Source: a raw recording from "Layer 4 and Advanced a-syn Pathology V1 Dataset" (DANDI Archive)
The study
Alpha-synuclein preformed fibrils, which seed Lewy-like aggregates, were injected into mouse primary visual cortex (V1), and neuronal calcium was imaged there in vivo months later. The collection follows layer 4 activity at 3-6 months after injection, and a different mouse line at a later stage.

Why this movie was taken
It is one of many routine runs, not chosen for what it shows, and may be uneventful. It is a spontaneous activity run in live Scnn1a-Cre:GCaMP8s mouse 1271, 3 months after injection; the file does not say whether this mouse got fibrils or was a control. Two-photon imaging of GCaMP8s, targeted mainly to layer 4 excitatory neurons; it brightens when they fire and does not label aggregates. Left: fluorescence, fixed contrast. Right: same field, rise above each pixel's 30th percentile in this clip (dF/F), black 0% to white +90%; fine speckle is noise, embossed edges are tissue motion. Clip 0-59.6 s, 150 frames, each averaging 4 raw frames taken at 10 per second (0.4 s per frame), so brief events are blurred. Excerpt of a 3000-frame run; rigidly aligned, smoothed, bleaching not corrected. Scale not recorded; the picture may be rotated or mirrored.

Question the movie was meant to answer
Which cells, if any, change in calcium signal without a recorded visual stimulus, when, and are changes isolated or shared across the field?

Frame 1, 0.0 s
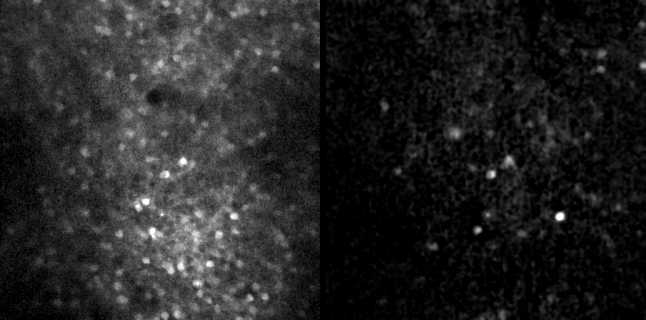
The tissue is living mouse V1, where layer 4 excitatory neurons receive visual input from the thalamus, excite one another and pass signals on to layer 2/3, while local inhibition keeps firing sparse. When a neuron spikes, calcium enters through voltage-gated channels and binds GCaMP8s, which brightens and then fades as calcium is cleared. With no recorded stimulus, firing should reflect ongoing thalamic drive, recurrent input and arousal. Alpha-synuclein is a presynaptic protein, so seeded aggregates could disturb this balance, but this mouse's treatment is unknown and the reporter cannot show aggregates.

The network begins in a sparse, uneven state. Many small somata sit in diffuse fluorescence, probably neuropil plus out-of-focus cells, and a round dark gap is probably a blood vessel. Only about ten or so somata stand clearly above their own baseline: one is at or near the top of the +90% scale, a few are moderate, and the rest are faint. These cells are scattered among quiet neighbours, so there is no field-wide event now. Several of the brightest somata show little rise, so their brightness probably reflects indicator level or steady calcium rather than a fresh burst. A single frame cannot tell whether the active cells are rising or decaying.

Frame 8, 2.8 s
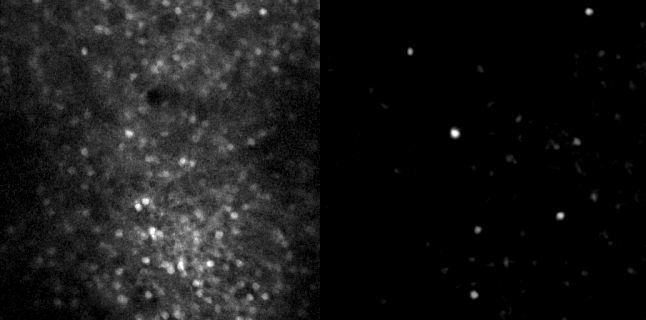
Activity passes from one set of scattered neurons to another, as expected of sparse ongoing firing. The pair near the field's centre that was active at the start fades to about 25% above baseline by 1.6 s and is close to baseline by 2.8 s. A cell to their right flares by 0.4 s and declines over about two seconds, probably one burst followed by slow calcium clearance or a few trailing spikes. By 1.6 s a neuron near the upper edge and one near the lower edge have switched on. A third, in the upper left, climbs to a peak near 2.4 s. The cell below the vessel-like gap strengthens from a moderate, diffuse glow to a strong, compact signal, so it was rising. The strongest starting cell stays high through 2.4 s, suggesting repeated spiking. Their staggered timing argues against one synchronous event.

At 2.8 s fluorescence drops by about 13% within one 0.4 s step across the whole field, and the strongest cell dims with it. Diffuse regions and bright somata lose a similar fraction, and even the vessel-like gap darkens. Quieter neuropil would not be expected to dim all of them alike, so an illumination change or slight axial movement is more likely than a pause in firing.

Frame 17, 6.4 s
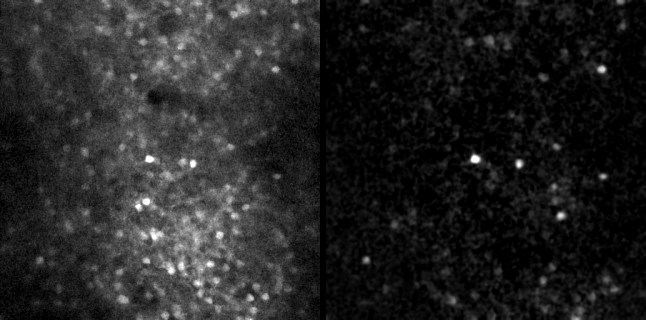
Activity keeps passing between individual layer 4 neurons, each on its own time course, while the field-wide signal recovers. The cell below the vessel-like gap is still strong at 3.2 s, weakens from 4.0 s and is near baseline by 6.4 s, as expected when spiking slows and calcium is cleared. The strongest cell of the opening seconds regains the top of the scale by 4.0 s and stays strong past 5 s. Its dip at 2.8-3.2 s matched the drop of the whole field, so it probably did not pause. GCaMP8s decays faster than this several-second plateau, so repeated spiking probably sustains it.

Two close neighbours near the centre do not fire as a unit: one switches on at 4.4 s and peaks around 5.6 s, while the other stays moderate until it jumps by 6.0 s.

By 4.0 s the fluorescence between somata has largely returned and several distant cells have brightened, some remaining raised to 6.4 s. This could be a weak shared rise in input, but recovery from the same optical or axial disturbance would look similar. Most somata remain quiet, so this is not a network-wide burst.

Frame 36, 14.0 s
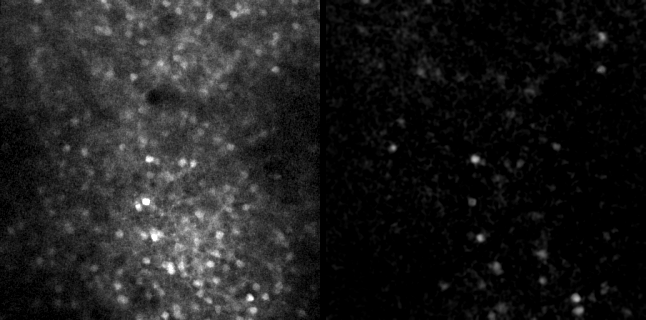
Layer 4 keeps handing activity between small sets of neurons, but the sets now differ in how long they stay active. Of the two strongest cells near the centre, one falls to under half its peak by 7.6 s. The other holds near the top of the scale through 8.8 s, then remains moderately raised to 14.0 s, probably because continued spiking at a lower rate keeps replenishing its calcium.

Two neurons in the lower centre switch on between 7.6 and 8.8 s and stay elevated. By 10.4 s another lower cell, one at the bottom edge and a small left-hand group have joined, making this the busiest stretch so far. Their partly overlapping onsets could reflect shared input, but the cells fade at different rates and most neighbours stay quiet. At the lower right, one cell of a touching pair jumps to the top of the scale by 12.4 s, while its partner, raised since about 9 s, shows no matching rise, so even these neighbours are driven separately.

At 14.0 s the diffuse signal dips again. Cells stay well registered across this dip, so sideways movement does not explain it; quieter neuropil or a small axial shift both could.

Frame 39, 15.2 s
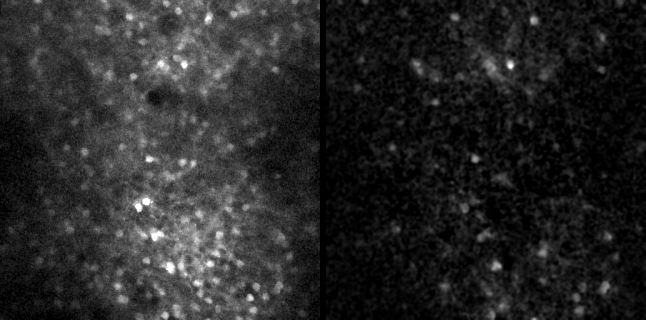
Layer 4 activity now spreads into the upper field, where several neurons brighten almost together. A cell just above the vessel-like gap is quiet at 14.4 s, switches on by 14.8 s and is stronger still at 15.2 s, as expected of a fresh burst. Two neurons near the upper edge brighten over the same interval, while the lower-right pair and the persistent central cell fade.

Beside the bursting cell, a diffuse, elongated patch rises in parallel, and a fainter one farther left builds too. These probably reflect active neurites or out-of-focus cells, which would fit locally shared thalamic or recurrent input. Fluorescence between somata also recovers, first in the upper field and then across the whole field, and a few lower cells brighten modestly by 15.2 s. A small axial shift could contribute to that general rise, but hardly explains one compact cell brightening so much more than its neighbours. Most somata still stay quiet.

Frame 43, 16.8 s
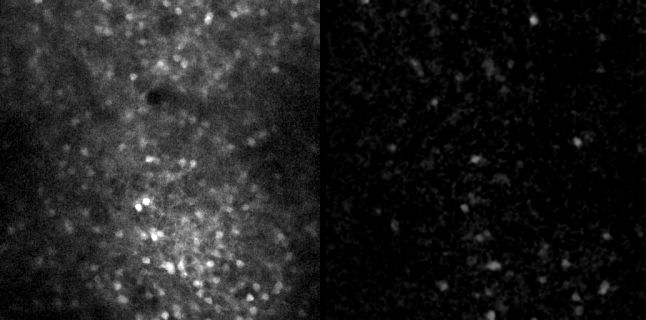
The upper-field burst ends quickly while other neurons take brief turns firing. The cell just above the vessel-like gap dims from 15.6 s and is near baseline by 16.8 s, as expected when spiking stops and calcium is cleared. The diffuse patch beside it fades more slowly, suggesting it is not simply that cell's own glow and probably includes other neurites or out-of-focus cells.

One of the two upper-edge neurons fades while the other stays active. Near the centre, one neuron peaks at 15.6 s and another at 16.0 s, so they do not fire as a unit. The first belongs to a bright, near-touching pair left of centre, and its partner shows only a weak, flat rise. A cell on the right brightens at 15.6 s, weakens, then brightens again at 16.8 s, probably a second bout of spiking.

Fluorescence between somata dips again across the field by 16.8 s. The tissue is steady here, with cells holding position, so quieter shared input is plausible, though a small axial or illumination change would look the same.

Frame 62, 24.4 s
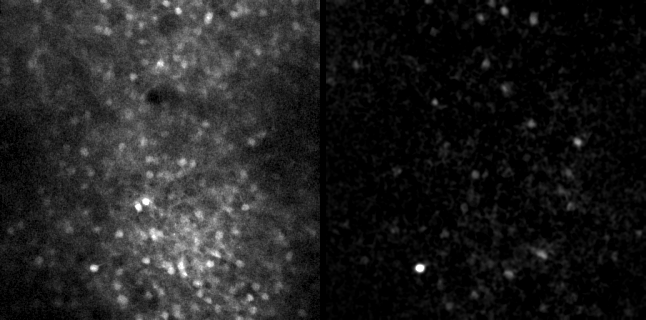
Layer 4 stays in sparse, unsynchronised firing, then one neuron breaks away with the strongest response of this interval. This lower-left cell fires twice: it rises to about two thirds of the scale at 22.4 s, subsides to about +30% by 23.2-23.6 s, then climbs again to the top of the scale by 24.4 s. A first burst was probably followed by a stronger, longer one, as its close neighbours stay near baseline and tissue movement, which is slight here, would not single out one compact soma.

Other cells keep slower schedules. A neuron left of centre climbs from 18.0 s, eases near 20.4 s, recovers to a modest peak at 22.4 s and fades by 24.4 s, too long for one brief burst. The right-hand cell weakens at 18.0 s, brightens at 19.2 s, eases, then strengthens again at 24.4 s, supporting recurring bouts. One upper-edge neuron remains active throughout, while its neighbours change.

At 19.2 s the diffuse signal is low in the lower right but raised above, so local input may differ, though uneven tissue tilt could look similar.

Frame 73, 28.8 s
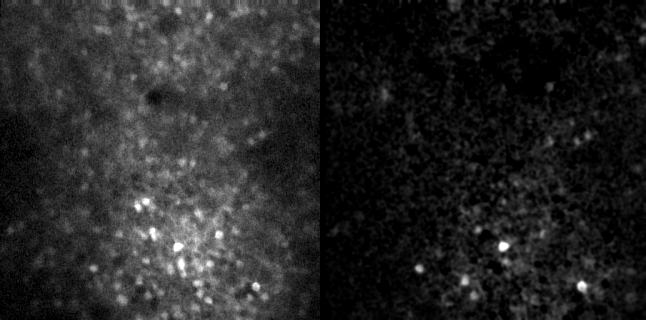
Layer 4 shifts from one dominant, persistently active neuron to a new set of bursts as the tissue starts to move. The lower-left cell stays near the top of the scale through 27.6 s, then falls to a moderate level by 28.4-28.8 s. Repeated spiking probably sustained it for over three seconds before firing slowed. A neuron to the right of the vessel-like gap is silent at 26.8 s, bright at 27.2-27.6 s and faint by 28.4 s, as expected of a short burst. The recurring right-hand cell keeps its moderate rise, and its close neighbour joins by 27.6 s before both weaken.

By 28.8 s, two well-separated lower neurons reach or approach the top of the scale from near baseline at 28.4 s, and two more lower cells step up in the same 0.4 s. Shared input could do this. But frame-to-frame displacement has been several times larger since 24.8 s, and at this step many other somata lose contrast and become dark gaps. A focus shift therefore probably helps to set the common timing, although the two strongest rises are far larger than those of their surroundings. I would not read this as a network-wide event.

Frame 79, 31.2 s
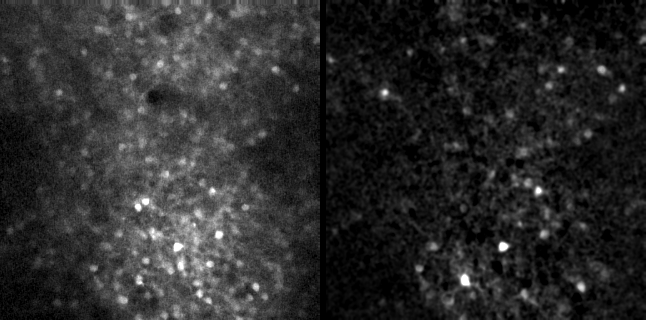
Layer 4 now combines sustained firing in one neuron with staggered recruitment of others, then a rise shared by the whole field. Of the two lower neurons that rose together by 28.8 s, one holds at the top of the scale through 31.2 s, probably sustained by repeated spiking. The other stays strong until about 30.0 s, then eases. This divergence suggests that any shared trigger did not set how long each fired.

A third lower neuron weakens by 29.2-29.6 s, then climbs again from 30.0 s to the top of the scale at 31.2 s, consistent with renewed, accelerating spiking. Right of centre, one neuron switches on at 30.0 s and persists, while its close neighbour joins more weakly at 30.4 s, perhaps through common local input.

From 30.8 s diffuse fluorescence swells across upper and lower field alike to its highest level so far, and the somata more than 25% above baseline double in number by 31.2 s. Compared with their own surroundings far fewer cells are added, so most of the gain follows the shared signal. Common neuropil drive could produce it, but the tissue is still moving and somata regain some sharpness, so a focus change may contribute.

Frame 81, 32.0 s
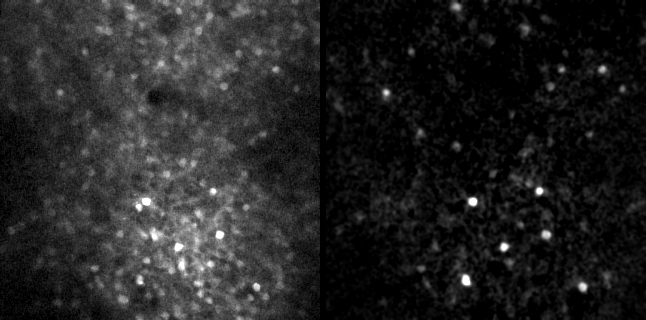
Another layer 4 neuron joins the active set abruptly, while cells that were already firing mostly continue. This neuron, one of a bright, closely spaced pair left of centre, is near baseline at 31.2 s, at or near the top of the scale by 31.6 s and still there at 32.0 s. Such a fast rise probably reflects a high-frequency burst. Its partner shows no matching rise, so the drive or the cell's response to it is selective even between near-touching somata.

The two strongest lower neurons remain high, though one eases by 32.0 s. The persistent neuron right of centre also holds while its weaker neighbour fades, so their brief overlap did not last. Another neuron below it strengthens more gradually, perhaps through slower or later spiking.

Diffuse fluorescence falls across much of the field by 32.0 s, clearest in the upper part. The compact active somata stay bright, so their signals are not simply neuropil; quieter shared input or a slight axial shift could explain the dip.

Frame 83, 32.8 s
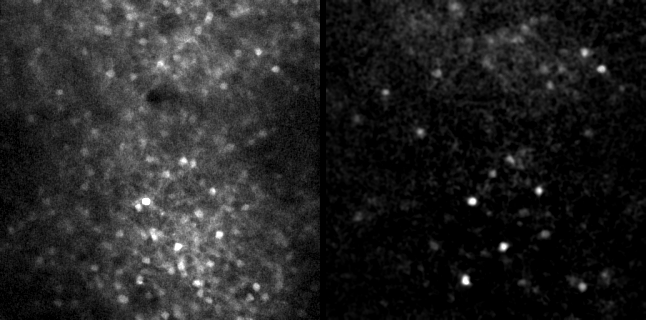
Layer 4 firing partly shifts toward the upper field, while a few lower neurons keep their calcium high. The cell left of centre that fired abruptly by 31.6 s is still near the top of the scale, as is a persistent lower neuron, so continued spiking probably replenishes their calcium. The other strong lower cell, toward the right, fades by 32.4 s. The neuron below the persistent right-of-centre cell also falls steadily, so its gradual rise was only a short bout.

Two neighbours in the upper right strengthen together: one is nearly silent at 32.0 s and clearly active by 32.8 s, while the other was already firing. A left-sided neuron peaks at 32.4 s and another in the upper left appears only at 32.8 s, so recruitment remains staggered.

Diffuse fluorescence rises from 32.4 s and is concentrated in the upper field by 32.8 s, while the lower field stays dark. Regional neuropil input could produce this, but a slight tissue tilt would look similar.

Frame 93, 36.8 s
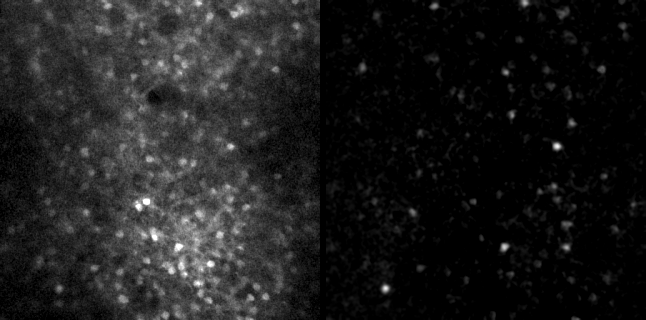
Layer 4's strong, long-lasting bursts run down, leaving weaker activity until new cells take over. The cell left of centre that fired abruptly by 31.6 s fades from 33.2 s and is faint by 35.6 s. The persistent neuron right of centre and the lowest strong cell decline over similar seconds-long courses. GCaMP8s decays faster than this, so spiking probably tapered rather than stopping at once. The remaining lower neuron instead dips by 33.2-33.6 s and partly recovers by 36.0 s, suggesting renewed firing.

Replacements arrive at different speeds. A lower-left neuron builds from about 34 s to a strong signal at 36.8 s, probably through accumulating spikes, whereas a neuron in the right half of the field is near baseline at 36.0 s and bright by 36.4-36.8 s, more like a sudden burst. An upper neuron is active from 34.4 s and fades after 36.4 s.

The upper diffuse signal is gone by 33.6 s and returns weakly twice, at 34.4 s and around 36.0-36.4 s. Scattered faint somata at 36.8 s may reflect weak firing or a slight focus shift.

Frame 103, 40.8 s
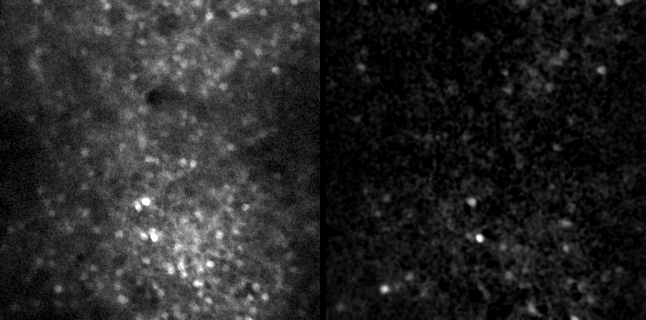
Layer 4 firing concentrates into a few sustained neurons as the earlier active set runs down. Left of the lower centre, one neuron ramps from near baseline at 37.2 s through a moderate level at 37.6-38.0 s to the top of the scale by 38.4 s. It remains bright through 40.8 s, so accelerating and then repeated spiking probably maintains its calcium. The bright-pair neuron just above it, which had fired strongly from 31.6 s, also switches on again by 38.8 s, holds a moderate level, briefly strengthens at 40.4 s and eases. Local input could reach both, with a weaker and differently timed response in the upper cell.

The lower-left cell stays strong through 40.4 s and eases slightly by 40.8 s. The right-half neuron that brightened suddenly stays moderately raised to about 38.4 s and fades by 39.6 s, so continued spiking probably followed its initial burst. The previously strong lower neuron is weak by 38.8 s.

Diffuse fluorescence rises in the upper field around 38.0 s, then more widely at 40.8 s. Neuropil input may contribute, but the tissue shifts and lower somata look distorted at 40.8 s, so movement probably does too.

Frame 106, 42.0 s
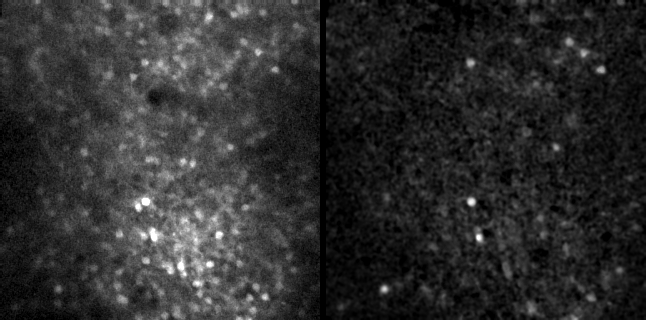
Layer 4 firing spreads back into the upper field through staggered recruitment, while fluorescence across the whole field begins to swell. Of three neighbours at the upper right, one stays active throughout, a second is clear by 41.6 s and the third joins at 42.0 s. A neuron above the vessel-like gap is near baseline at 41.6 s and bright at 42.0 s, so it probably fired a sudden burst. Shared input could link these late onsets, but most nearby cells stay quiet.

The moderately active cell of the bright close pair dims at 41.2 s, then climbs strongly by 42.0 s, probably through renewed spiking. The stronger neuron below it eases only a little, so the two end at similar levels after different courses, and any common drive does not set both outputs.

Several lower somata brighten only around 41.2 s, with irregular outlines suggesting movement, which may also contribute to the pair cell's dip. By 42.0 s the diffuse rise is the largest so far, in upper and lower field alike. Widespread neuropil input is possible. The vessel-like gap brightens almost as much, however, so scattered out-of-focus light or a small axial shift must contribute.

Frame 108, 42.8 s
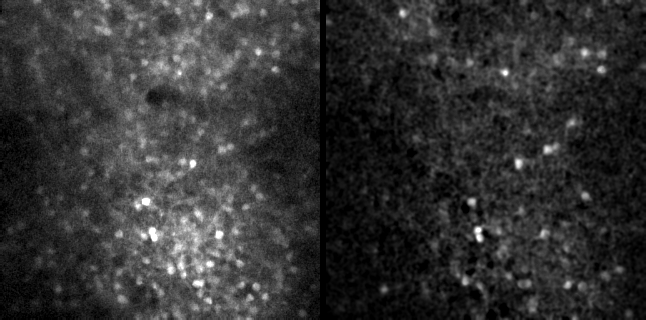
Layer 4's field-wide rise now reaches its height, with new firing standing out in a loose band of neurons on the right side of mid-field. Mean fluorescence peaks at 42.8 s, at about three times its usual elevation, and the somata more than 25% above baseline roughly triple from 41.6 s. Against their own surroundings only about twice as many are active, so most of this is a shared, diffuse signal. Neuropil input would fit, but the tissue is moving and the vessel-like gap brightens equally, so scattered light or a focus change also contributes.

Within the band, one neuron right of centre is modest at 42.4 s and bright by 42.8 s. Next to it, the left member of a close pair rises steeply while the right stays at its earlier level, and a third cell farther up brightens. These near-coincident rises could reflect locally shared input.

The neuron above the vessel-like gap fades from 42.4 s but is still moderately raised at 42.8 s. A compact cell to the right of the gap is weak at 42.4 s and strong at 42.8 s. In the upper right, one of the three neighbours drops out while another joins.

The lower-left cell declines. The soma below the bright pair's upper cell shows a second, touching bright spot, possibly a neighbouring cell, but dark gaps beside lower somata suggest movement may contribute there.

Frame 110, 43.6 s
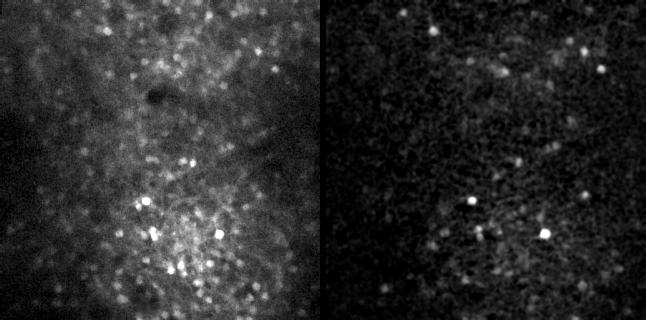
Layer 4's mid-field volley proves brief, and firing concentrates again in a few separate neurons. The loose band of cells on the right is already much weaker by 43.2 s and only modestly raised at 43.6 s. This joint fading fits a short, locally shared input, though a momentary focus shift could also have contributed to the band's brightening.

A neuron in the right part of the lower field climbs from moderate at 42.8 s to the top of the scale at 43.6 s, probably through accelerating spiking. The upper cell of the bright left-hand pair strengthens again too. The touching spots below it dim, yet both remain distinct, favouring two neighbouring cells.

In the upper left, a neuron builds steadily from 42.8 s to a strong signal at 43.6 s. The compact cell near the vessel-like gap eases but stays raised, beside a diffuse, elongated patch, probably neurites or out-of-focus cells. Diffuse fluorescence falls by about a third, although the whole field remains about twice its usual level. The new responses strengthen while that shared signal declines, so they are not simply part of a general rise.

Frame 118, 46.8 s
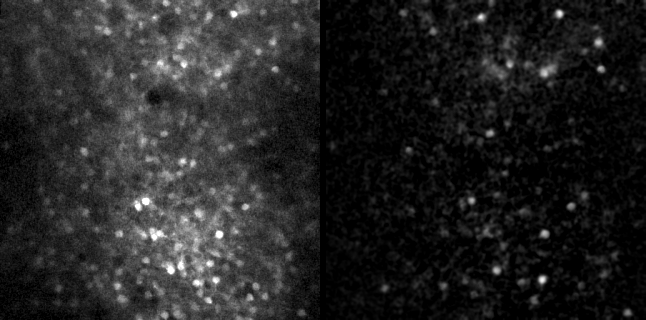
Layer 4 changes its active set in two closely spaced steps, first in the lower and central field, then in the upper field, while the field-wide rise ebbs. By 45.2 s two lower neurons and one between the vessel-like gap and the centre have switched on. One lower cell and the central one are at their height around 45.6 s and then fade, while the other lower cell stays bright to 46.8 s, so a shared trigger, if there was one, did not set how long each fired. The strong lower-right neuron holds near the top of the scale to 44.8 s, then runs down to a moderate level, probably through tapering spiking.

At 45.6 s several upper neurons brighten together. An elongated patch in the upper right also rises, and a compact soma stands out within it by 46.4 s, perhaps because active neurites and a cell share local input. The cell above the gap joins by 46.0 s.

Fluorescence peaks a second time at 44.0 s, in upper and lower field alike, and falls toward its usual level only by 46.8 s. This time the vessel-like gap hardly brightens, which fits a signal from the surrounding tissue, such as neuropil, better than a uniform change in light. Dark gaps beside somata show that movement still contributes. By 46.8 s the lower field is low while upper patches persist, so the late activity is local.

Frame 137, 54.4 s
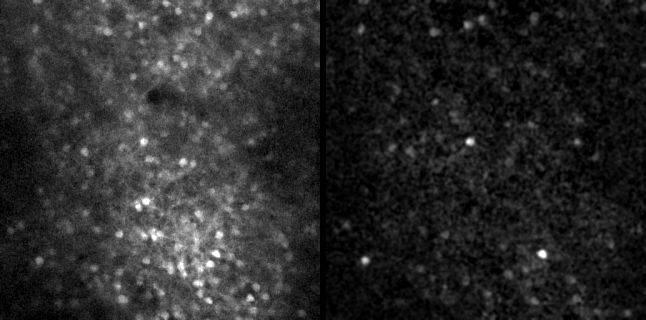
Layer 4's patchy upper-field activity runs down while a few isolated neurons dominate. The two diffuse upper patches, with compact somata inside them, persist to 50.4 s and are faint by 52.0 s. Lasting several seconds, they fit sustained local input to clustered cells and neurites rather than one burst.

A lower-right neuron, near baseline at 48.0 s, reaches the top of the scale by 48.8 s and stays high through 54.4 s, probably sustained by repeated spiking. The previously strong cell just below it weakens as it rises, revives modestly at 50.4 s, then fades. A far lower-left neuron joins by 52.0 s and persists.

Three close neighbours below the vessel-like gap are weakly active together at 49.2-50.4 s, then quiet. Only the leftmost flares, from 54.0 s and strongly by 54.4 s, so shared weak activity does not bind them to burst together.

The tissue is steadier than in the preceding ten seconds and the gap keeps its shape, so these slower changes are more likely to reflect the cells themselves.

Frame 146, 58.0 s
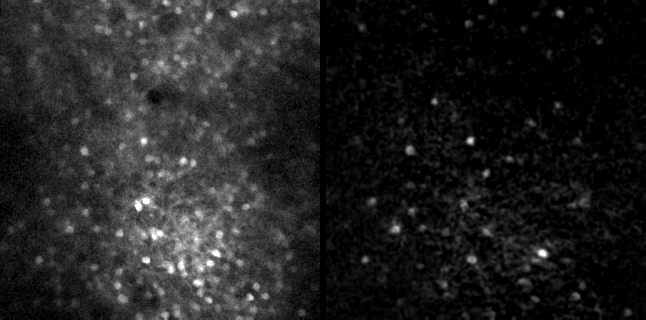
Layer 4 keeps two neurons firing for several seconds while weaker cells take turns around them. The cell below the vessel-like gap that flared by 54.4 s holds near the top of the scale through 57.2 s, then falls by about a quarter by 58.0 s, so its flare became sustained firing, probably repeated spiking that starts to slow. The lower-right neuron weakens gradually from about 56.4 s to 57.6 s and returns nearly to full strength at 58.0 s, consistent with slower spiking and a renewed burst, while the far lower-left cell settles at a weaker level.

Others are briefer: a neuron near the bottom peaks around 55.6-56.0 s and fades by 56.8 s, and one at the upper right rises at 56.4-56.8 s, peaks near 57.2 s, then eases. By 58.0 s several scattered lower and left-sided neurons brighten together, perhaps through weakly shared input.

Diffuse fluorescence disappears from the upper field as streaks appear in the lower field. The tissue shifts abruptly at 57.6 s after a long steady spell, so movement probably contributes to that regional contrast, to some of the late, modest rises and perhaps to the lower-right cell's final dip.

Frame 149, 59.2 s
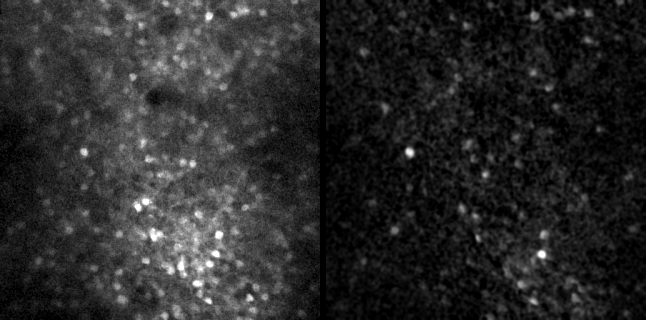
Layer 4 hands its strongest firing from one sustained neuron to another, and the clip nears its end without a field-wide burst of cells. The cell below the vessel-like gap dims from 58.4 s and is only a faint, diffuse patch by 59.2 s, so its firing probably stopped or slowed sharply. A left-sided neuron climbs from moderate to the top of the scale by 58.8 s and is still strong, though lower, at 59.2 s, probably after a fast burst. A central cell peaks at 58.8 s and then falls in step with it, which could reflect a shared trigger or chance.

The lower-right neuron stays strong, and a close neighbour above it joins by 59.2 s. Most other lower and left-sided cells that brightened around 58.0 s fade, so that apparent joint rise was brief.

At 59.2 s several upper-edge neurons brighten as diffuse upper-field fluorescence returns. Shared input is possible, but the field is being displaced more than at most earlier times, and dark, distorted edges in the lower field suggest movement contributes.

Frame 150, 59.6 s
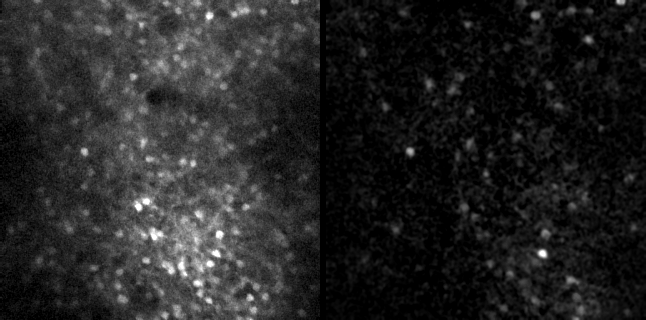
Layer 4 ends the clip as it began, with a few neurons firing strongly among mostly quiet neighbours. The left-sided neuron dims further but is still clearly raised, so its spiking has probably slowed and calcium is being cleared. The lower-right neuron stays near the top of the scale, probably through continued spiking, while its neighbour above remains only moderate. The central cell keeps fading.

Most of the upper-edge neurons that brightened at 59.2 s are already weaker, so that joint rise was brief. One upper-right neuron strengthens instead, and a soft patch appears left of the vessel-like gap. With no later frame, neither can be confirmed as a burst. Diffuse fluorescence falls over the left and upper field but lingers at the lower right; the tissue is still moving, so a small tilt or focus shift may contribute.

Across the minute, the clearest changes were cell-specific and staggered. Weaker rises shared by the whole field, largest around 31 s and 42-46 s, came while the tissue was moving and could not be cleanly separated from it. None of this reveals whether fibrils were injected.

